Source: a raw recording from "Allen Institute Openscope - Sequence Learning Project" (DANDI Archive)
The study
Head-fixed mice passively watch three 2 s natural movie clips (A, B, C: greyscale footage of mice and their surroundings) while a multi-plane two-photon microscope images four visual cortical areas at two depths each. Random-order sessions come before and after training on the fixed sequence A-B-C. The study asks whether cortical neurons come to predict a learned sequence, and whether this is common to several areas.

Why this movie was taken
It is one plane and about one minute of a random-order session, with 3 earlier training sessions on record; it was not chosen for its content. Awake male mouse 680787 (103 days, Cux2-CreERT2;Camk2a-tTA;Ai93), primary visual cortex, 167 µm deep, 43 min into the session. GCaMP6f in upper-layer excitatory neurons brightens when a cell fires. Left: fluorescence. Right: dF/F against each pixel's median in this clip, 0% black to +24% white; flickering speckle is noise. 142 frames over 59.26 s (about 0.42 s apart, 4 raw frames averaged each); 1.21 µm per pixel. Onsets (s): grey -1.2, 8.8, 10.8, 14.8, 16.8, 22.8, 34.8, 56.8; A 0.8, 4.8, 20.8, 26.8, 30.8, 40.8, 48.8; B 6.8, 12.8, 18.8, 32.8, 42.8, 44.8, 46.8, 50.8, 58.8; C 2.8, 24.8, 28.8, 36.8, 38.8, 52.8, 54.8. Running speed 0 throughout. Motion-corrected by the authors, smoothed; no bleaching correction.

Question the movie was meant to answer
Does fluorescence in this field change over the minute, where, and is any change related to the clips or grey screen?

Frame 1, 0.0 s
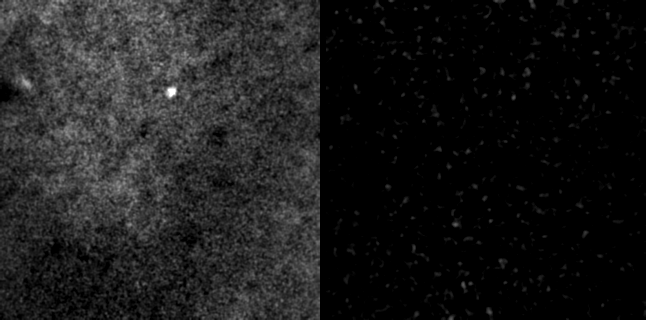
The system is a sheet of excitatory neurons in upper layer 2/3 of primary visual cortex, in an awake mouse sitting still. These cells combine thalamically driven input relayed through layer 4 with recurrent and feedback input. When one spikes, calcium enters through voltage-gated channels and GCaMP6f brightens within a fraction of a second, then dims over about a second. Layer 2/3 cells are known from other work to fire sparsely, so a given clip may engage only a few. The experiment probes whether clips A, B and C drive them, and, across the wider study, whether training on A-B-C leaves a prediction that random order can violate.

Just now the animal views grey, 0.8 s before clip A, and the field is quiet: dF/F holds only scattered speckle, with no soma-shaped rise. The fluorescence is mostly diffuse haze, probably neuropil, the mesh of labelled dendrites and axons, with dark gaps that are probably vessels or unlabelled cell bodies. One compact, soma-sized object is very bright yet has no matching dF/F signal, so it sits near its usual level. It may be a cell with high resting calcium or heavy indicator expression, rather than one firing now. Other resting somata would be hard to see, since GCaMP6f is dim at low calcium.

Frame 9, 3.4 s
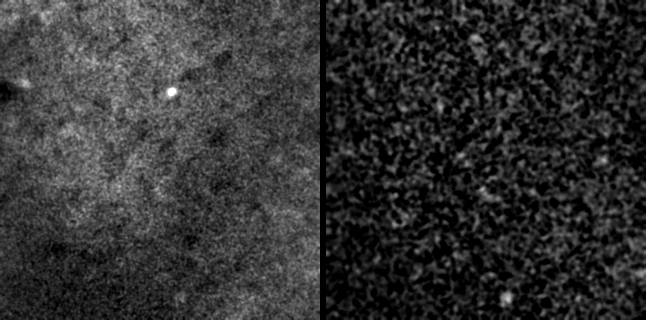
Layer 2/3 moves from quiet to sparse, brief firing once clip A replaces grey at 0.8 s. A soma in the middle of the field brightens first, in the frame at A's onset, and fades over about 0.8 s; that is so early that its burst may be spontaneous. A cell cut by the field's margin is strongly bright 0.5 s into A and has lost over half its rise 0.4 s later. A third, next to the steady bright cell, flares 1.3 s into A and is gone one frame later. Such short transients suggest small spike bursts, perhaps as different image features cross each receptive field, though spontaneous firing is equally possible after one presentation.

The diffuse signal also lifts during A, and lifts further across the field 0.6 s into clip C, when a weaker soma-sized spot appears far from the others. The lift at 3.4 s is about twice as large where labelling is dense as in the dimmest tissue, as summed activity in labelled dendrites and axons would be; stray screen light should add evenly. The steady bright cell still shows no dF/F beyond the field's own lift, consistent with a non-firing, calcium-loaded or overexpressing cell.

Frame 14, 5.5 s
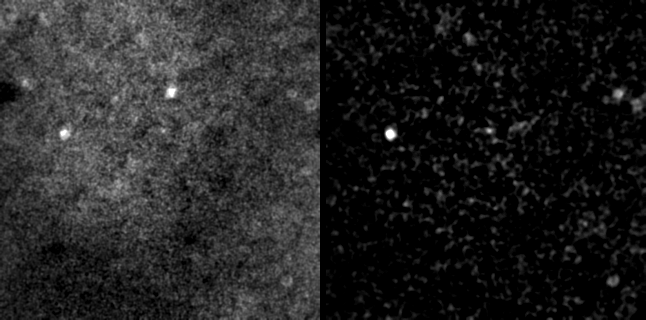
Sparse firing passes from one group of layer 2/3 cells to another as clip C gives way to A. The cell that was weakly bright at 3.4 s is dark by 3.8 s. A different soma then flares strongly 1.8 s into C and is mostly dim 0.4 s later. At 5.5 s, 0.7 s into A, a cell that had been silent becomes the strongest, with two weaker ones at the opposite margin. Another faint soma has been active since about A's onset and could carry over from C. These sudden rises and quick decays suggest short spike bursts. Clip features may drive them, but single presentations cannot exclude spontaneous firing.

The field-wide lift of 3.4 s falls by 3.8 s and returns more weakly at 4.2 and 5.0 s. The field does not shift sideways with it, and the 4.2 s lift is again larger in densely labelled tissue, so brief waves of neuropil activity remain a good explanation. A weak central spot is present at 4.2 and 5.0 s and absent at 4.6 s. It rises well above its own surroundings both times, so it is probably weak firing rather than a by-product of the lift.

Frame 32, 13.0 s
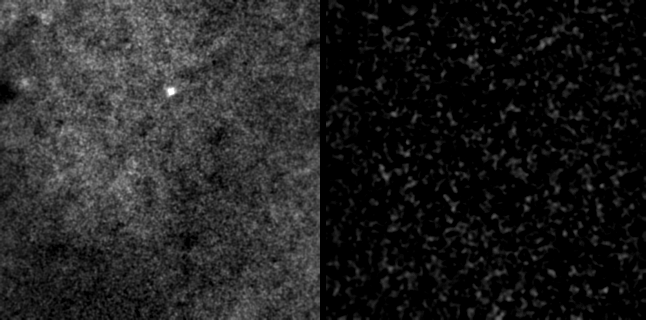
Layer 2/3 goes from sparse firing during the clips to near silence on grey. The cell that fired hardest at 5.5 s has decayed to a faint residue by 6.7 s, as expected once spiking stops and calcium is cleared. By then, late in A, a different soma is strongly active, and it stays active until 0.8 s into B. At 1.6 s into B three somata glow together: two neighbours, one of them ring-shaped with a dark nucleus, and a weaker one in the middle of the field. All three are dark at grey onset, so their bursts ended with the clip.

On grey, two other somata glow faintly at 0.4 s. Both were dark late in B, so they are not carrying over calcium; they may answer its offset or fire spontaneously. No clear soma-sized rise remains at 10.5 or 11.8 s, which fits a loss of visual drive, but grey is not wholly silent. Around the start of the second grey, the cell of 5.5 s fires briefly again at 10.9 s, and another soma at 11.3 s, probably spontaneously.

The diffuse signal stays low through both grey periods, in step with the loss of firing. It is only slightly higher 0.2 s into the next B, when no soma has yet responded clearly.

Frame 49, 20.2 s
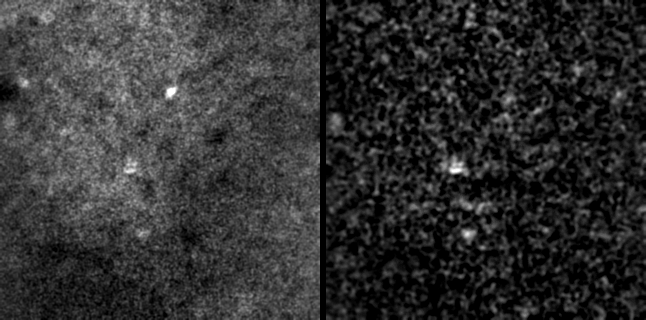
Layer 2/3 now gives its best sign of clip-related firing: the same central soma is strongly active 1.5 s into B and again 1.4 s into the next B. It was also weakly active 1.6 s into the first B, so it has now fired late in three Bs out of three. A second soma below it is faint the first time and clearer the second. A late B feature probably drives the central cell, since it is dark through the early part of each B.

Early in B the ensemble changes between presentations. At 13.4 s, 0.6 s into B, a soma that was also active 0.8 s into the first B fires strongly, yet it stays dark through the next B. There, 0.5 s in, a cell near the margin gives the largest transient so far, and by 1.0 s it is fading while a soma touching the steady bright cell flares.

During grey these cells are silent by 15.6 s, and only an edge cell is briefly bright at 17.7 s, probably spontaneously. The diffuse signal nevertheless lifts at 17.2 s on unchanging grey, mostly in one half of the field. Neither a clip nor screen light explains that; spontaneous neuropil activity probably does. Slight movement distorts cells at 20.2 s, but not at 14.3 s.

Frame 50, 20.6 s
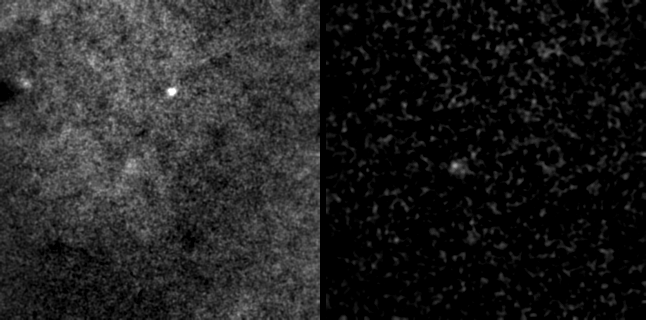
The late-B response ends before the clip does: both layer 2/3 cells are already dimming 1.8 s into B. The stronger soma keeps a modest dF/F residue, less than half its level one frame earlier, while the one below it is almost back to baseline. Spiking has probably stopped or slowed, leaving calcium to be pumped out and buffered as GCaMP6f dims over a few hundred milliseconds. A short burst tied to one late feature of B would look like this. No new soma has clearly become active.

The diffuse signal drops across the whole field in the same 0.4 s. The cells distorted at 20.2 s look compact again, but the field as a whole has not shifted, so settling tissue is a poor explanation for the fall. Neuropil activity ending with the same late feature would explain it.

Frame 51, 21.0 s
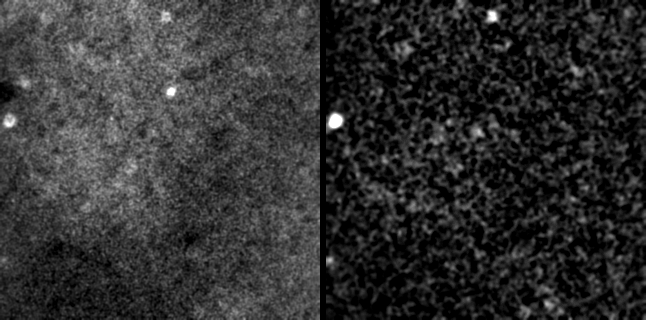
Layer 2/3 hands its activity to different cells as clip B gives way to A: one soma at the field's margin, dark at 20.6 s, is now the strongest, and a smaller one near another margin also rises. The late-B soma has faded almost into the speckle, as expected once its calcium is cleared. Only 0.2 s of A has passed. Retina-to-cortex delay and indicator rise can just fit that window, but because each frame averages about 0.4 s, spikes from the end of B or spontaneous bursts are equally possible.

The strong cell appears as a ring, with GCaMP6f in its cytoplasm and its nucleus dark, as in a healthy neuron. The steady bright cell looks solid, which could mean indicator filling its nucleus, though display saturation at its centre could hide a ring.

The diffuse signal lifts again without distortion or displacement of the cells, and about twice as much in densely labelled tissue as in the dimmest. That favours neuropil activity over lateral movement or screen light; a small axial shift cannot be excluded.

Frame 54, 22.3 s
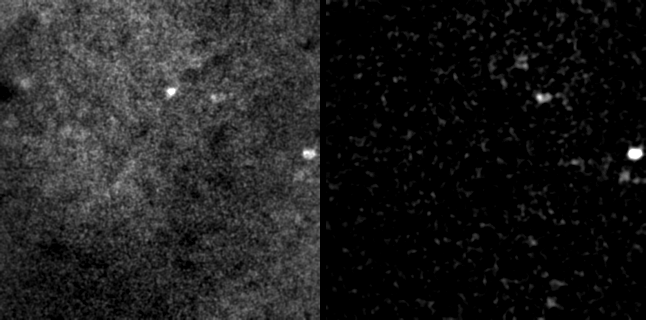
Layer 2/3 moves through a succession of briefly active cells during clip A rather than sustaining one ensemble. The margin cell that was strongest at 21.0 s keeps only a faint residue 0.6 s into A and is gone by 1.1 s, so its spiking was probably a short burst. A soma at the opposite margin, silent until then, is strongly active 1.1 s into A and stronger still at 1.5 s, suggesting continued or repeated spiking rather than one early burst. At 1.5 s a weaker spot also rises near the steady bright cell.

That spot is not the neuron that flared 1.3 s into the first A: it lies well over a soma's width away. The first-A neuron itself is faintly active again 1.1 s into this A, which is a hint, no more, of a shared mid-A feature.

The diffuse signal falls, recovers and falls again in successive frames while the new margin cell stays bright, so the neuropil and this soma follow different inputs. The active cells look slightly distorted at 22.3 s, but the field has not shifted, so movement is a weak explanation for the fall.

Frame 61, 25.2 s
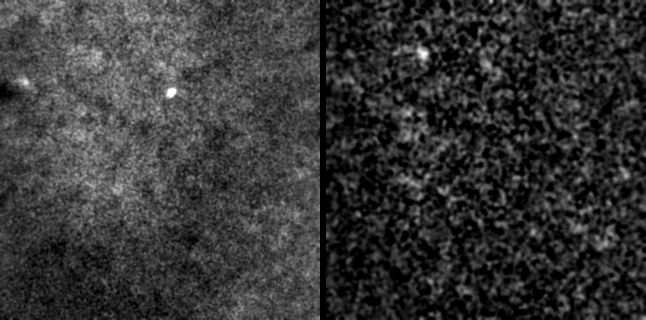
Layer 2/3 recruits more cells at the end of clip A, then falls nearly silent as grey replaces it. At 22.7 s, 1.9 s into A, one soma flares strongly from baseline and another rises at the margin, while the earlier margin cell is weakening. By 0.3 s into grey the flaring soma is gone and the margin cells keep only faint residues; by 0.7 s the field is quiet. Loss of visual drive plus calcium clearance would explain this. A soma was also strongly active 1.9 s into the A that began at 4.8 s, but it is a neighbouring cell, not this one.

Grey is not wholly silent. The diffuse signal climbs across the field 1.2 s in, as high as in many clip frames, with the screen unchanged, so neuropil can be active without a clip. At 1.6 s a cell beside the dark gap fires and is fading as C begins, so its burst is probably spontaneous; C cannot have caused it. At 25.2 s, 0.4 s into C, a different soma rises weakly. The diffuse signal lifts again, as early in the first C, and about twice as much in densely labelled tissue, as neuropil driven by C would; the lift during grey shows that a clip is not required.

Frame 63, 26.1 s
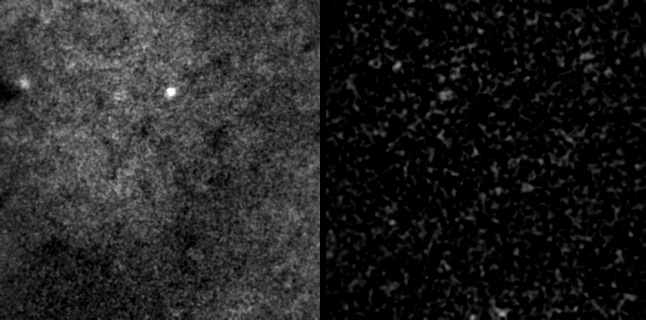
Layer 2/3 briefly activates several separated cells early in clip C, then falls almost silent while the clip is still playing. The soma that was weakly active 0.4 s into C is gone by 0.8 s, when two compact somata to one side of the steady bright cell flare from near baseline, with weaker spots near the margins. By 1.3 s all have disappeared. Near-simultaneous short bursts driven by a shared C feature could produce this, but the first C gave only one weak soma at 0.6 s, so a reliable response is not established.

The diffuse signal stays high at 0.8 s and collapses in the same step as the somata. The fall fits GCaMP6f decay: the indicator can lose most of a transient in 0.4 s once spiking stops, in fine processes as in cell bodies. The field does not shift, and the steady cell's outline varies no more than usual, so tissue movement is not needed to explain the loss. One faint soma persists at 1.3 s, possibly with slower activity.

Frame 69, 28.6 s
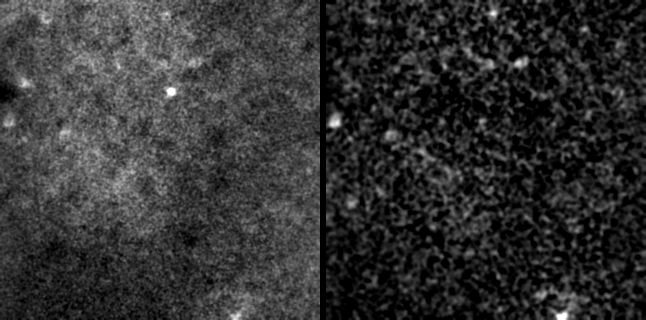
Layer 2/3 again recruits several scattered cells near the end of clip A, after sparse firing for most of it. At 1.8 s into A, a soma cut by the field's margin is by far the strongest, and another at a different margin, below the dark gap, is also strong; both were near baseline 0.4 s earlier. Weaker somata join them. The cell below the dark gap was also active, less strongly, 1.9 s into the previous A, but the strongest late-A soma has been a different one in each of the three presentations where late-A firing showed. No single late-A cell dominates. The diffuse signal lifts too, but these somata rise far above it.

The cell beside the dark gap follows a different course. It rises 1.7 s into C, peaks as A begins, and fades over more than a second, longer than a single small transient, so some spiking probably continued. A did not start this burst. It is the cell that fired during grey near 24.4 s, which favours spontaneous firing. The late-B soma is faintly active 1.7 s into C, so its input is not wholly exclusive to B. Another soma flares only briefly, 0.5 s into A.

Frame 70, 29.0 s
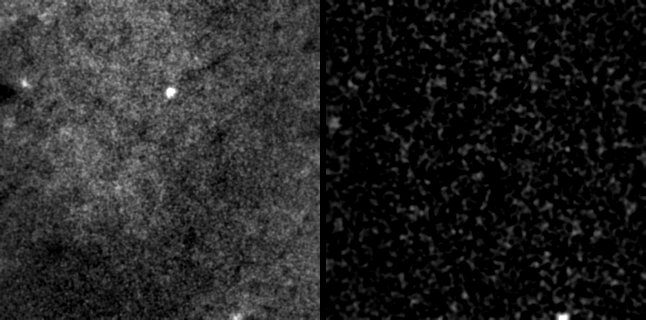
Most of the late-A ensemble falls silent as clip C replaces A, but one layer 2/3 cell stays strongly active. The soma cut by the field's margin is still far above baseline 0.2 s into C, having lost only about a quarter of its rise, probably because it fired a longer or larger burst whose calcium has yet to clear. This activity began in A, so C did not start it. The cell below the dark gap keeps only a faint residue, and the weaker somata merge into the speckle. No new soma answers C yet, though 0.2 s leaves little time for a visible response.

The diffuse signal also falls sharply across the field, as neuropil calcium would once the late-A input ends. The cells keep their positions and the steady bright cell its size, so movement is not needed to explain the fall. The persistence of the margin cell through it supports real, separate activity there.

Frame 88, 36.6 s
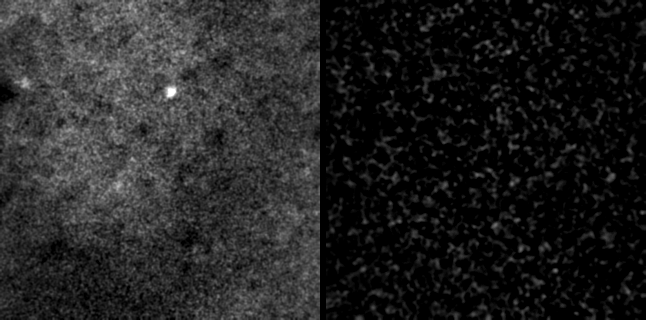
Layer 2/3 passes activity through different cells during the clips, then goes quiet on grey. The cell cut by the field's margin goes dark by 0.6 s into C, stays dark at 1.0 s, and fires a second burst, as large as the first, 1.5 s into C. So this is renewed firing and not one long burst: calcium clears within about a second between the two. It decays again as A begins. A different soma then flares with weaker companions 0.7 s into A; by the A-to-B changeover they have faded, and a cell next to the steady bright one and another at the margin are active.

One ring-shaped soma, its nucleus dark, dominates 1.2 s into B. It lies far from the late-B cell, which stays near baseline throughout this B. That is the late-B cell's first failure in four presentations, so its response is frequent but not certain, as cortical responses often are.

Few somata stand out on grey, and none at 0.5 or 1.8 s, again consistent with lost visual drive. The diffuse signal is low on grey but also during C, so the clips do not lift it uniformly.

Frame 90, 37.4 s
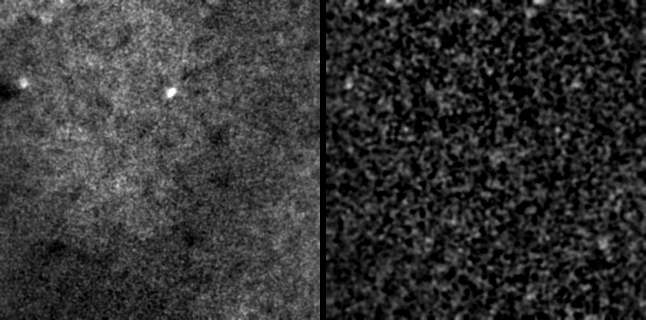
Layer 2/3 leaves its grey-screen quiet only weakly as clip C begins. Two somata at one margin are just detectable 0.2 s into C, when a faint soma on the opposite side of the field is still dark; by 0.6 s that soma and the cell beside the dark gap have also risen. None approaches the large transients seen earlier, so each probably fired few spikes, if any. The cell beside the dark gap has already fired during grey and across a C-to-A changeover, so its rise is weak evidence for a response to C.

The diffuse signal climbs in two successive steps after C's onset, as it also did early in the C that followed grey at 24.8 s. A gradual rise fits neuropil driven by renewed visual input. The field does not shift as it rises. This lift is spread almost evenly over dense and dim tissue, however, so some screen light or fluorescence from out of focus may be mixed in.

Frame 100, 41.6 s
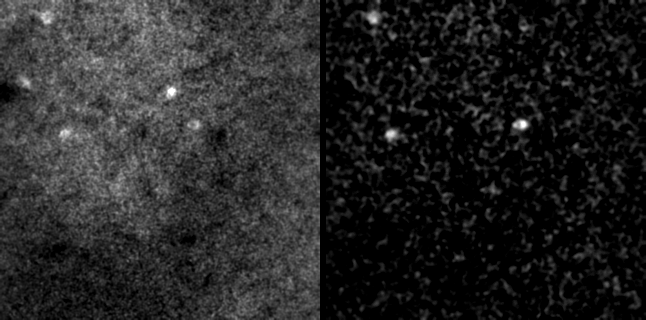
Layer 2/3 responds weakly and differently to two back-to-back C clips, then activates three well-separated cells early in clip A. In the first C, two faint somata at 1.4 s, one of them the late-B cell, give way to two others at 1.9 s; one of these two is the soma that flared 1.8 s into the movie's first C. In the second, none stands out at 0.7 s, one soma fires at 1.1 s, and a different cell near the margin is bright at 1.5 s and already fading at A's onset. This mismatch argues against a strong, reliable C response, although weak firing could be lost in the noise: in this mouse line many single spikes go undetected even at high magnification (PMC8060029).

By 0.8 s into A, three somata are clearly active, including one near the steady bright cell; one of them had already begun to rise at 0.4 s. The diffuse signal is falling then, so a field-wide lift does not explain them, and short spike bursts probably do. One of the three is the cell that fired hardest 0.7 s into the A of 4.8 s, which suggests a shared early-A feature, but it has also fired during grey and late in an A, and it did not mark the other As in the same way.

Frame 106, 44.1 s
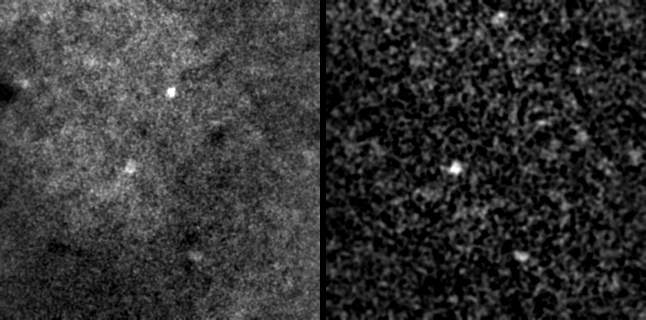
Layer 2/3 keeps passing activity between small sets of cells as clip A gives way to B. The three somata active 0.8 s into A are dark by 1.2 s, when a ring-shaped neuron flares; it too is gone 0.4 s later. With the diffuse signal steady, these losses fit short bursts ending and GCaMP6f dimming quickly. Several somata, most of them near the margins, then light up 0.1 s into B, too early for B to be the likely cause, so they probably fired late in A.

One of the three early-A cells fires again 0.5 s into B, at the same position and after a dark gap. Its activity is therefore not exclusive to A: it may respond to a feature shared by both clips, or fire spontaneously.

The field nearly falls silent 0.9 s into B, then one soma fires strongly at 1.3 s with a weaker one below. The strong one is the late-B cell of 8.4, 14.3 and 20.2 s, back after missing the previous B; its timing within the clip again agrees to within about 0.3 s. The weaker one is not its earlier partner but a cell that twice fired late in C. The diffuse signal lifts too, though far less than these somata.

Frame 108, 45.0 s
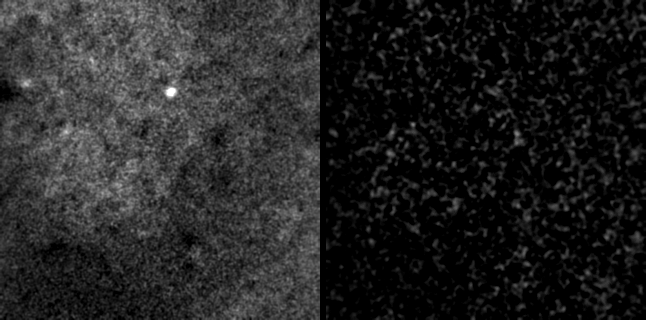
The mid-to-late-B burst ends before the clip does, and layer 2/3 is nearly silent as a second B begins. The late-B cell falls from a large transient to a faint, patchy residue by 1.8 s into B, while the one below it is lost in the speckle. GCaMP6f dims on this timescale once a short burst stops and calcium is cleared. The same cell was also fading 1.8 s into B at 20.6 s, so both rise and fall repeat at the same point of the clip, which supports a brief B feature driving it. A weak soma at the margin persists at 1.8 s and then fades.

No cell clearly answers the new B, but 0.2 s leaves little time for a response. The diffuse signal drops mostly in the first of these steps, alongside the late-B cell, as expected if neuropil and soma lose the same input.

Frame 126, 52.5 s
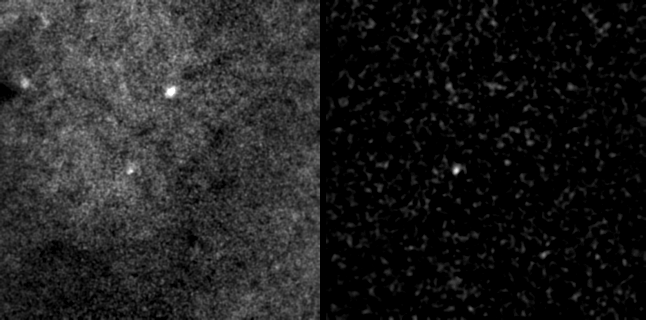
Layer 2/3 now gives firmer evidence for late-B firing. The late-B cell is strongly active 1.4 s into the B of 44.8 s, its largest transient yet, and again 1.3 s into the B of 50.8 s; at 1.7 s, now, that second transient is already halfway down. It is dark early in each B and throughout the A between, so each is renewed firing. In the B of 46.8 s it stays silent through the whole late window. It has thus fired late in six of eight Bs, always 1.3 to 1.6 s in, with weaker rises late in a few Cs and none late in A or on grey. That consistency is very unlikely by chance, and a late feature of B probably drives it. In other work layer 2/3 cells answer a repeated movie with such brief, well-timed but unreliable episodes (PMC8397750).

The failure falls within a lull. From 46.7 s, through that B and the following A, the diffuse signal sinks to near its grey-screen level although clips are playing, and recovers only 0.9 s into the next B. A drop in arousal or adaptation to three Bs in a row could lower both. A few cells still fire in the lull: one for over 0.4 s midway through B, one near the margin 0.4 s into A. As the diffuse signal recovers, another fires strongly with neighbours.

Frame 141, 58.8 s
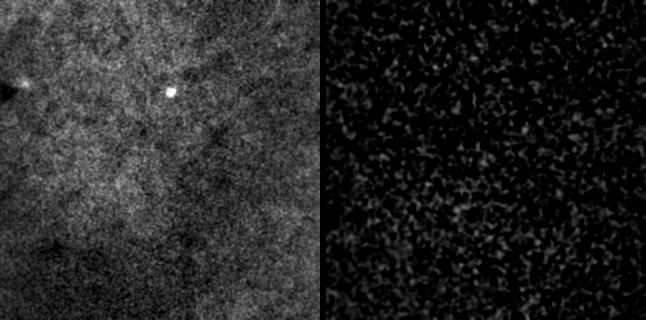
Layer 2/3 fires sparsely through two back-to-back C clips, then falls silent on grey. The late-B cell is dark 1.0 s into the first C, as expected once its burst ends and calcium clears, and no soma clearly stands out then or at 1.8 s, but one fires briefly at 1.4 s. At 0.7 s into the second C, one margin cell is strongly active, far above a simultaneous diffuse lift; by 1.9 s it is dark and two weaker somata have risen. One of these is the cell that fired late in the Cs of 2.8 and 36.8 s, so it has joined three Cs of seven, too few to call a response. In the previous C pair no cell stood out at 0.7 s into the second clip, so spontaneous firing explains the margin burst as well as C does.

Both weaker cells are gone 1.2 s into grey, and the field is still quiet at B's onset, again fitting lost visual drive. The diffuse signal is low on grey, though little lower than during parts of these Cs.

Over the minute, changes are mostly brief bursts in scattered cells, without lasting drift. Late-B firing in one cell is the clearest clip-related signal, and both firing and diffuse signal are on average lower on grey. This random-order minute alone cannot test sequence prediction.

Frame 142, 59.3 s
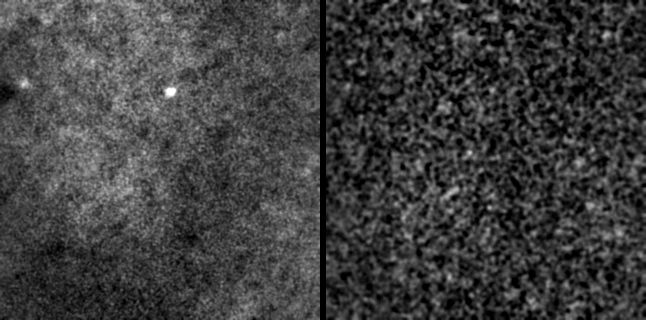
Layer 2/3 comes out of its grey-screen quiet as a diffuse rise, without clear firing in individual cells, 0.5 s into clip B. The dF/F background climbs across the whole field in one step, the largest lift of the minute. A few faint patches sit slightly above it, but none forms a convincing soma like the earlier transients, so any firing in these cell bodies is probably weak.

Lifts also came early in two earlier Bs and two Cs that followed grey, so renewed visual input may be driving neuropil, the summed activity of many fine dendrites and axons. In other work, layer 2/3 neuropil answers visual stimuli more reliably than nearby cell bodies do (PMC5519560). This lift is only modestly larger in densely labelled tissue than in the dimmest, so some added screen light or out-of-focus fluorescence remains possible. The cells do not shift and the steady bright cell keeps its shape, so movement is a poor explanation.

The late-B cell remains untested here, because the movie ends before the window in which it fired.

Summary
Layer 2/3 excitatory neurons combine relayed visual input with recurrent and feedback input. Spikes admit calcium, GCaMP6f brightens, and the signal fades as calcium is cleared. Here the cells fired sparsely, in short bursts that passed between small, changing sets. The field was quiet at 0.0 s and cells began flaring as the first A started (0.8 s). The largest transient came 0.5 s into a B (19.3 s). One soma fired 1.3 to 1.6 s into six of eight Bs (8.4, 14.3, 20.2, 44.1, 46.2, 52.1 s) and failed in two (near 34 and 48 s). Several cells fired late in A at 28.6 s, and three early in A at 41.6 s. One margin cell fired two separate bursts, at 28.6 and 30.3 s. Grey was mostly quiet, with occasional bursts, probably spontaneous, at 10.9, 11.3, 17.7 and 24.4 s. The diffuse signal rose and fell repeatedly, sank during a lull from 46.7 s, and jumped at 59.3 s, without lasting drift.

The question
Largely yes. Fluorescence changes briefly in scattered somata, while the very bright cell shows no clear dF/F. Changes relate to the screen in two ways. First, clips outdo grey: about two detectable active cells per frame against 0.6 on grey, and a higher diffuse signal, with exceptions both ways (lifts on grey at 17.2 and 24.0 s; low during the clips near 48 s). On average that diffuse difference is about three times larger where labelling is dense than where it is dim, so neuropil activity explains it better than screen light. The field did not shift with the lifts. Second, one soma prefers late B: no other position in the field was as consistent, and shuffling clip identities did not reproduce it. It also rose weakly late in a few Cs. A and C gave no equally reliable cell. With only seven or eight repeats, weaker preferences cannot be judged, and one random-order minute cannot test learned prediction.

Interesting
1. One soma stays very bright and never clearly shows dF/F. It may have indicator in its nucleus, high calcium or poor health, or be autofluorescent; its centre is too bright on this display to tell a filled nucleus from a ring. I am confident it is steady, unsure why. A z-stack, two-wavelength excitation and post-mortem nuclear staining would separate these.

2. A soma at the same position is active at 0.7 and 0.8 s into two As (5.5, 41.6 s), late in another (28.6 s), early in a B (43.3 s) and at the start of a grey (10.9 s). Internal state or recurrent input may set its timing more than one clip feature. I am confident of the position, unsure of the cause. Many repeats with spike inference and pupil tracking would test this.

3. The late-B cell failed at 48 s, in the third B in a row, while the diffuse signal sat near its grey level through that B and the following A, without running. Either adaptation to the repeated clip or a dip in arousal could silence the cell and neuropil together. Confident of the lull, low confidence in its cause. Its failure near 34 s came without such a lull, so state is not the whole story. Pupil and face video, with blocks of repeated B against B after other clips, would separate them.

